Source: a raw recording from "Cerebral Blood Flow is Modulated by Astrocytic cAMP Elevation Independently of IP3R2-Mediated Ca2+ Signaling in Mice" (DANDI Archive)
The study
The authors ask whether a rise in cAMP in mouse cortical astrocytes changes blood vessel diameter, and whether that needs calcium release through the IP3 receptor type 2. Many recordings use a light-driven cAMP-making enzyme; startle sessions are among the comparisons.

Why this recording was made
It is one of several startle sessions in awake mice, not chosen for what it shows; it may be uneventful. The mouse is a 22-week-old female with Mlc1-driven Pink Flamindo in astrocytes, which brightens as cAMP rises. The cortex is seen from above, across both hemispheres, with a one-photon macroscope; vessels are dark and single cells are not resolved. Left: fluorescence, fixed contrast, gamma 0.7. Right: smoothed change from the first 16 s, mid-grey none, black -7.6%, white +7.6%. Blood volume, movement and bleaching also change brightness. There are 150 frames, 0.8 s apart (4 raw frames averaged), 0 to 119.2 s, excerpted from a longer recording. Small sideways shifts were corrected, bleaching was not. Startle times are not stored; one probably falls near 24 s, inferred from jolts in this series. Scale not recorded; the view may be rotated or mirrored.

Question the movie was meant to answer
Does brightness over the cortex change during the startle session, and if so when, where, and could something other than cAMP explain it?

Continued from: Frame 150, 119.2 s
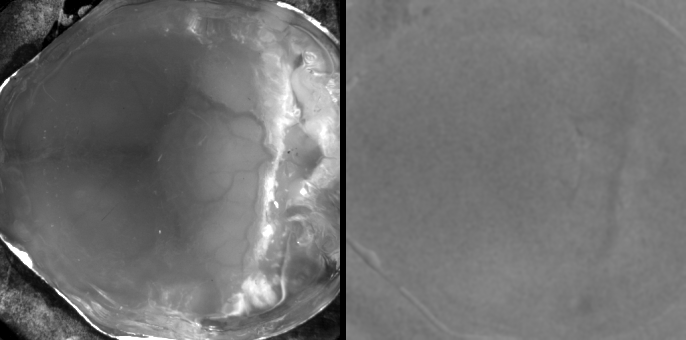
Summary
Astrocytes surround cortical vessels, and Pink Flamindo reports their cAMP, but haemoglobin in those vessels absorbs its light. Brightness therefore mixes cAMP with blood and movement. The tissue wavered by a few tenths of a percent until a weak dimming at 16–22 s, deepest in a band beside the bright margin. At 23–24 s, probably at the startle, the view shifted and both hemispheres brightened, peaking at 25.6 s near 5%, with the midline near 10%. Most of this was lost between 26.4 and 27.2 s. A second jolt and surge at 28.8–29.6 s collapsed by 30.4 s. Surface vessels darkened at 27–32 s, probably with more blood, and at 32.8 s the hemispheres were about 1.5% and the region between the sinus arms about 3% below baseline. From 33.6 s a venous Y brightened, levelled off near 38–42 s and had mostly faded by 54 s, as if extra flow had cleared deoxyhaemoglobin. A faint glow of about 1% built from about 42 s on the flanks and around the inner vessel and stayed level to about 79 s. A further movement-like surge at 83–86 s left one flank and the inner tissue about 1–2% brighter for several seconds, with brief vessel darkening and no clear Y. From 98 s the whole brain dimmed and a faint dark Y appeared, clearest near 109 s. By 119.2 s the hemispheres lay about 0.7% below baseline.

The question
The movie answers partly. Brightness clearly changes. Broad surges at 24–26.4, 28.8–29.6 and 84–84.8 s are strongest along the midline and flanks, and the slower changes at 33.6–54 s and 101–112 s follow veins. Something other than cAMP can explain all of these. The surges rise and largely collapse within one or two frames, faster than cAMP usually changes, and the first two come with clear shifts of the view; the Y follows dural sinuses, which lack astrocytes. The weak glow at about 42–82 s is the best cAMP candidate. Its pace is reasonable, since noradrenaline-driven cAMP took about 33 s to peak elsewhere, but startling air puffs gave no significant cAMP rise in that work (PMC6981284). Four other startle sessions show a similar late glow, yet blood volume, focus or uneven bleaching could produce it, and even cAMP-blind GFP changes by about 1% when mice start to run (PMC12119086). A small cAMP rise is neither shown nor excluded, and the startle time is only inferred.

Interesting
1. The sinuses and an outer surface vein brightened together for about 15 s while the hemispheres only recovered from a dimming of about 1.5%, and the same Y darkened faintly at 102–112 s. This could be deoxyhaemoglobin washout after increased flow and its reverse; changes in venous calibre would look similar. I am fairly sure the signal is vascular, less sure of the mechanism. Two-wavelength reflectance, flow imaging and a cAMP-insensitive red fluorophore would test it.

2. The midline brightened by about 10% and lost most of it within seconds at 24–27 s. Movement raises intracranial pressure in mice (PMC8802326), which could squeeze blood from the sagittal sinus. Confidence is moderate, because brain displacement is also present. Intracranial pressure, muscle recordings and body video would test it.

3. The tissue between the Y's arms darkened most at about 32.8 s, twice as much as the hemispheres. If the arms are transverse sinuses, this may be midbrain or cerebellum, with a stronger local hyperaemia during arousal. Confidence is low; tilt or focus could contribute. Anatomical registration, stored startle times and repeated trials with local flow measurement would test it.

